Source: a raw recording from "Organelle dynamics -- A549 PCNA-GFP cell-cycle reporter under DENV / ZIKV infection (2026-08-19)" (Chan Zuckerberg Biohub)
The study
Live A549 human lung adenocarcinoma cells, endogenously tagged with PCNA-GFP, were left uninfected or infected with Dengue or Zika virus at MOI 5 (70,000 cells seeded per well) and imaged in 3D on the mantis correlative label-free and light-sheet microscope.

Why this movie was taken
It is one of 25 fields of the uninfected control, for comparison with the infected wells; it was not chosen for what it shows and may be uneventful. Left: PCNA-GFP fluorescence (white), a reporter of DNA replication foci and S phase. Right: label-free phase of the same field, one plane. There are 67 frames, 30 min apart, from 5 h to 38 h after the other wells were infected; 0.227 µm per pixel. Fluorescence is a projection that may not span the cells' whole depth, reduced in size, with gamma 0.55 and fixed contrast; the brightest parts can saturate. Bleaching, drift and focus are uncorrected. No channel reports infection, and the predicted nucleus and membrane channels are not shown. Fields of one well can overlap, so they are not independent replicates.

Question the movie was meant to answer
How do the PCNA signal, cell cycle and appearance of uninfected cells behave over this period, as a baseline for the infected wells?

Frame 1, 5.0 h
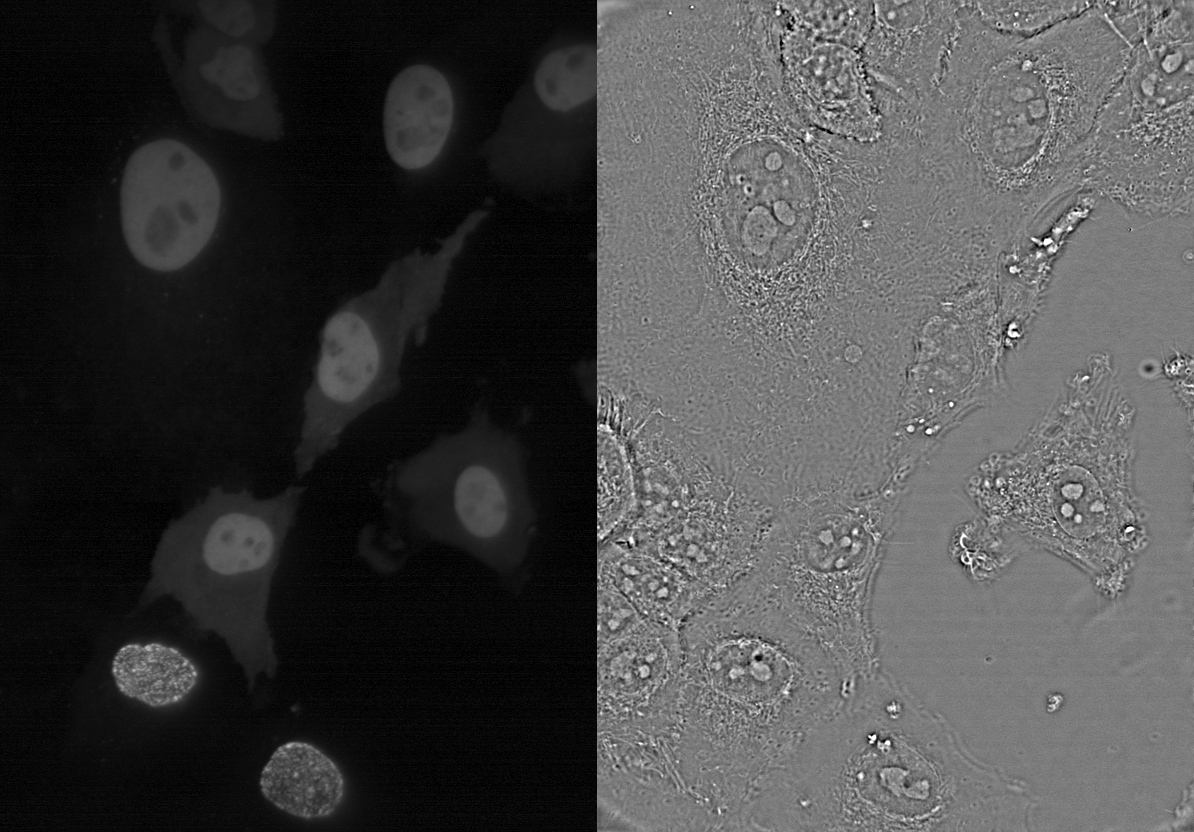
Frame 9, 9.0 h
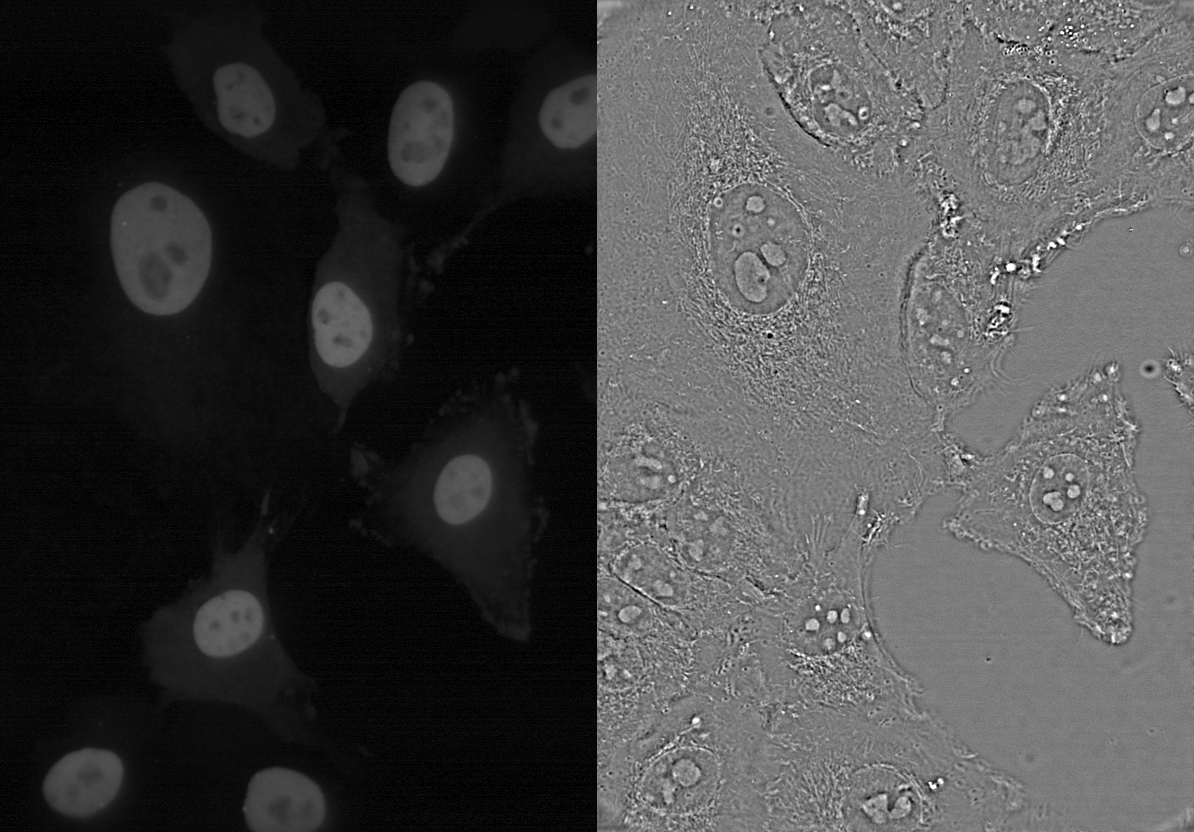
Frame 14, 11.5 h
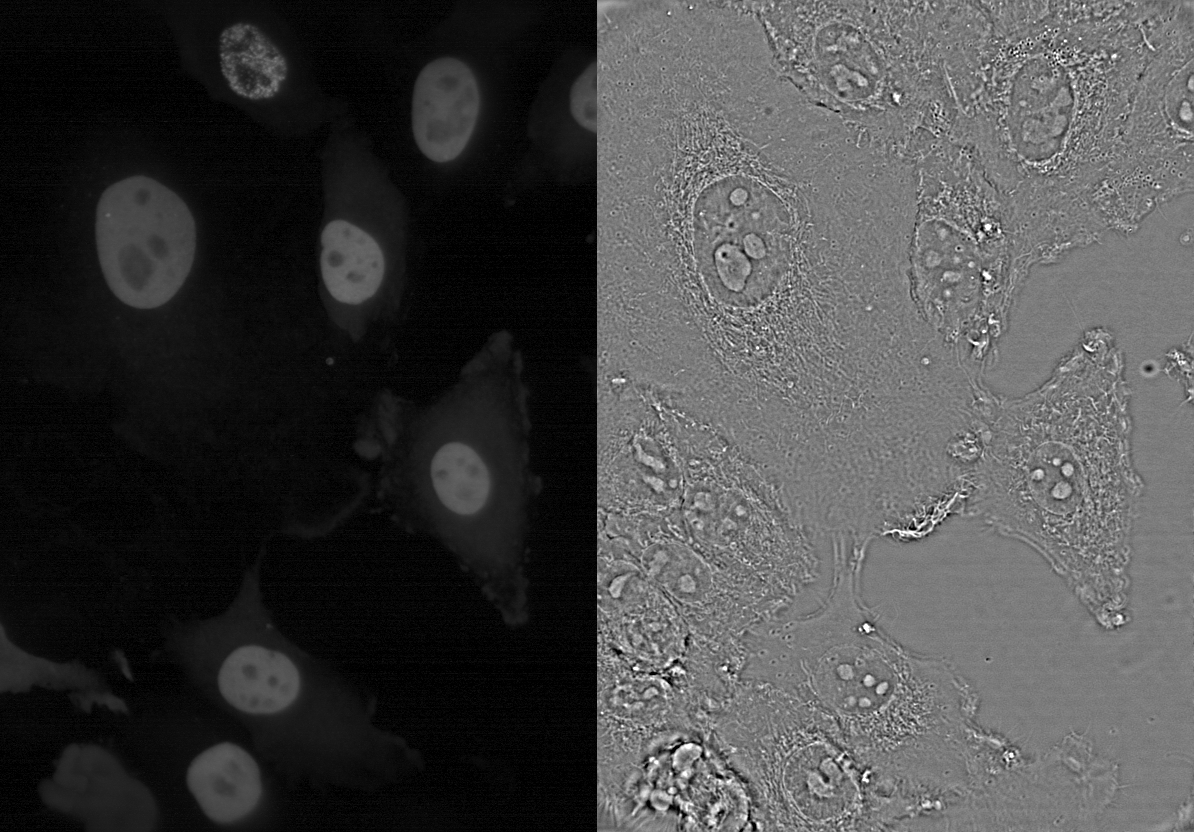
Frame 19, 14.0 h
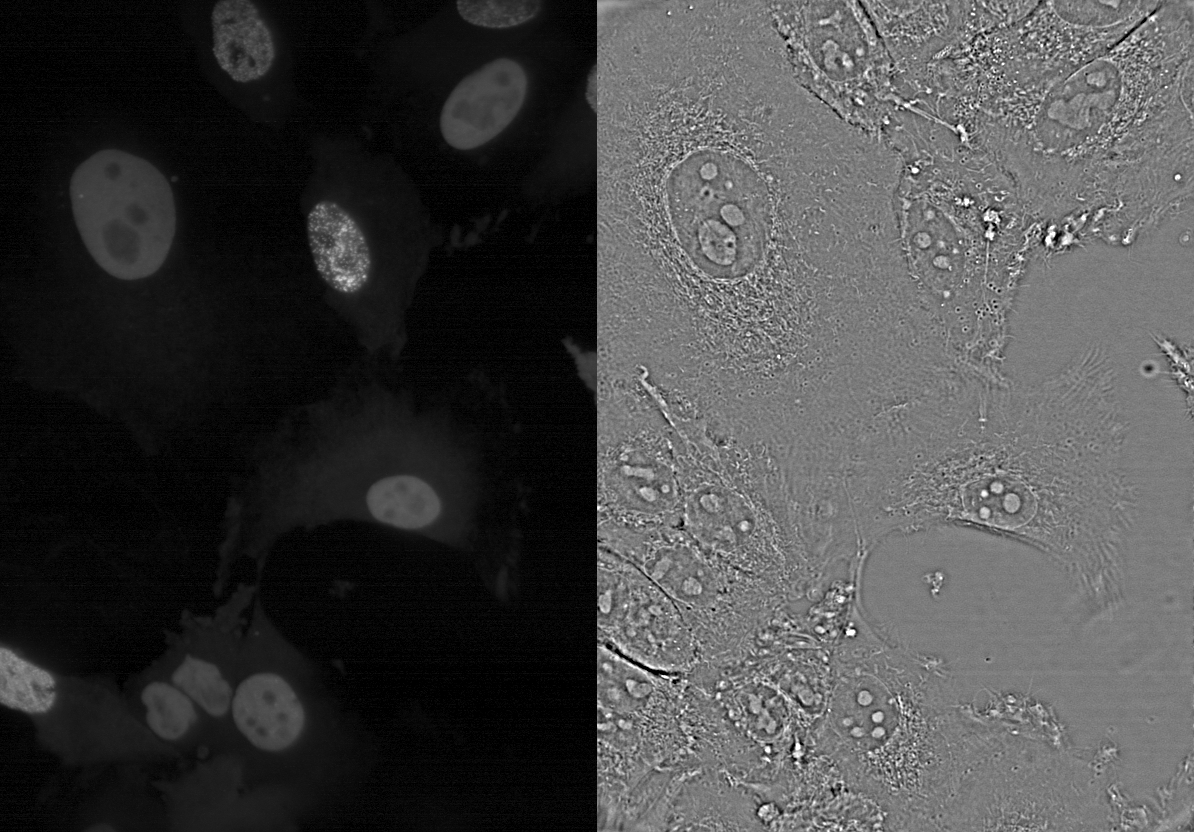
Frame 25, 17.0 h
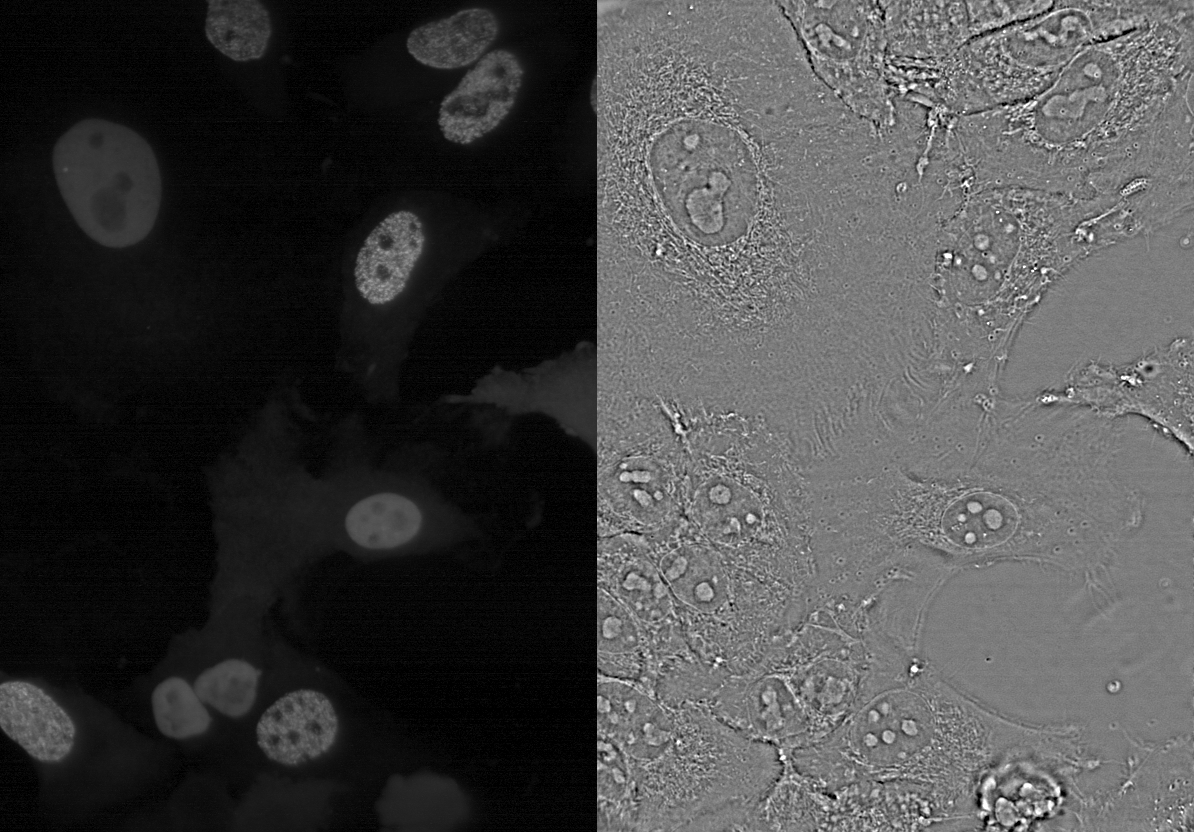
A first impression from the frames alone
Long S phases seem stretched in the fine-focus stage, while the late-cluster stage stays near 2-4 h. Seen: the elongated cell keeps dense fine foci from about 15 to 26.5 h, then goes from coarsening to diffuse between 27.5 and 31.0 h. The lower, top-edge, right-edge and large-nucleolus cells also pass from coarse clusters to loss in a few hours, and the original pair did so by 8.5-9.0 h. Total S phases were about 15.5-19.5 h. Inference: early and mid replication is the slow, variable part, while late heterochromatin replication runs at a more fixed pace. This would fit slow forks, few active origins or limiting nucleotides in the bulk of the genome. It also means the quick finish of the first pair does not show that they had a short S phase.

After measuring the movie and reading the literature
Late DNA-copying stage is short, not provably fixed
In 18 uninfected lung cancer cells that took 13.5-19.5 hours to copy their DNA, the final stage with large bright spots lasted about 2-5 hours, but whether it keeps its own steady pace or slows along with the rest could not be settled, because two of five image measures favoured slowing along, one was weak and two did not.

Three things were not tested: the rate of DNA synthesis, cells that were not imaged, and an independent well. The main test for a fixed late pace gave a split answer.

What is seen holds up. All three non-edge cells with a complete S phase in the main movie took 15.5-19.5 h, and the original pair finished at 8.5-9.0 h. Cells spend most of S with dense fine PCNA foci, then coarsen and lose them over a few hours. Over five fields of one well, 18 of 20 complete S phases lasted 13.5-19.5 h and two lasted 25.5 and 30 h; the coarse stage averaged 3.4 +/- 1.0 h, with 14 of 20 within 2-4 h. Coarsening is a ramp, so other cut-offs give 2.1 to 5.8 h. Long S phases are under-counted in a 33 h movie.

The inference that the late stage runs at a steadier pace is partly right. It varies less in hours, but not in proportion: in cells under 24 h, late CV is 0.19-0.27 against 0.12-0.13 for the rest. Late and earlier durations are uncorrelated, but simulated proportional cells give the same near-zero slope. A boundary-free test scaled time by total S length in 17 cells. Background fraction and medium-scale contrast favour proportional slowing: exponent 1.0, 12 and 13 of 17 cells concordant, unaffected by brightness, and surviving within-field permutation. Fine-scale contrast is weak (11 of 17, within-field p 0.155). Focus width shows no scaling and normalised skewness points the other way (5 of 17). I therefore put proportional slowing at about 50% and a fixed late pace at 30%.

The two extreme cells are the best support for the reader: the middle took 20.5 and 21.5 h against 9.6 h in the others. The 25.5 h cell ended at ordinary speed. The 30 h cell kept sparse late foci for 2.5-3.5 h, where the other 18 scored had at most 1 h. Two low-contrast cells from one field make no rule.

The projection merges depths, may miss part of a nucleus and clips the brightest foci; this could change focus size and contrast, and some disagreement between measures, but not easily the start or end of S. Forks, origins and nucleotides are untested. The reader's last remark is sound: the first pair's start was not filmed, so their S length is unknown.

The nearest paper opened timed the same stages in HeLa, with late S the longest and similar relative spread in each. What remains new is only the scaling test, which is inconclusive. More cells, independent wells, shorter intervals and EdU pulses are needed.

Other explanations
1. Fixed-pace late stage, variable earlier stages (the first reader). About 30%. FOR: small late SD in hours; no late-early correlation; in 2 of 2 extreme cells the middle took 20.5 and 21.5 h against 9.6 h on average in 18, with late stages of 1.5 and 4.0 h; the 25.5 h cell's terminal factor was 0.7-1.2 by the four measures tested, not the proportional 1.57. AGAINST: the 2 of 5 measures above; late CV is not smaller; the 30 h cell's sparse-focus tail lasted 2.5-3.5 h against 0-1.0 h in the other 18 scored cells, and its terminal factor was about 2.0 by d1 and d2, 1.5 by skewness but 0.5 by background fraction.
2. Independent variation of stages, neither fixed nor scaled. About 20%. FOR: near-zero late-early slope; relative late spread larger. AGAINST: background-fraction and d2 scaling.
3. Mid-S stall in rare cells, compatible with any of these. Plausible but n=2, one field, low-contrast traces.
4. Measurement artefact. The exact '2-4 h' is largely a choice of cut-off. Brightness does not remove the d2 and background-fraction scaling; late length versus brightness is rho 0.43, p=0.055. The projection may omit part of the nucleus, merges foci from different depths, is reduced in size and gamma-coded (I inverted the gamma) and brightest foci clip in some frames. This could shift focus size, contrast and sparse-tail length, and could produce some disagreement between measures. It cannot easily produce S onset or end. Focus was not independently controlled.
5. Phototoxic or culture slowing: untested. Total S falls with later start (rho -0.51, p=0.02), as a 33 h movie censors long S phases, so the mean is biased low.
6. Slow forks, few origins, limiting nucleotides: untested here.

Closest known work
Nearest: PMC3447815 (passages opened). Endogenous PCNA imaged live in HeLa by Chromobody; early 86 +/- 6, mid 102 +/- 7, late 244 +/- 17 min (mean, standard error, 15 cells), total 7.2 h. Same: sub-stages timed from PCNA pattern in single cells. Differs: late is the longest stage, cells were synchronised, and the passages read do not test scaling. Its errors imply CV about 0.27 for every stage (my calculation), so no specially constant late stage. Low-dose hydroxyurea prolonged S with an early-S-like fine pattern, the nearest analogue of a stretched fine stage. Left as new: only the test of sub-stage scaling against total S in unsynchronised A549 cells, and it is inconclusive.
PMC6423720 (passages opened): PCNA-timed G1, S, G2 and M are statistically independent in single cells; whole phases, not sub-stages, in the passages read.
PMC9139170 (passages opened): review; S length varies and depends mainly on temporal organisation of domains, local rate having limited influence.
PMC11387781 (passages opened): in MEF, HeLa and RPE forks are slower in early than late S; nucleosides sped forks only in early S in MEFs, and PCNA-timed S stayed similar with or without nucleosides.
PMC5464964 (passages opened): endogenous PCNA reporter; passages do not give this result.
PMC5077699 (abstract only): mitosis duration insulated from earlier variability.

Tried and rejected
Late versus total: rejected, late is part of total. Late versus early slope: simulated, cannot separate the models. Absolute contrast cut-offs: depend on brightness and threshold (1.4x on d1 gives a late-early correlation of -0.62 to -0.68, which I treat as threshold-dependent, though it also does not favour scaling). With the two extreme cells included, exponents in the last 4-6 h are too loose to use (combined 5-95% -0.3 to 1.5). Start-aligned scaling of the early stage: too loose. Large overlap of fields: not found. Infected wells: not opened. Published A549 S-phase length: none found. My first version gave the scaling reading 65%; the within-field and per-cell checks lowered it.

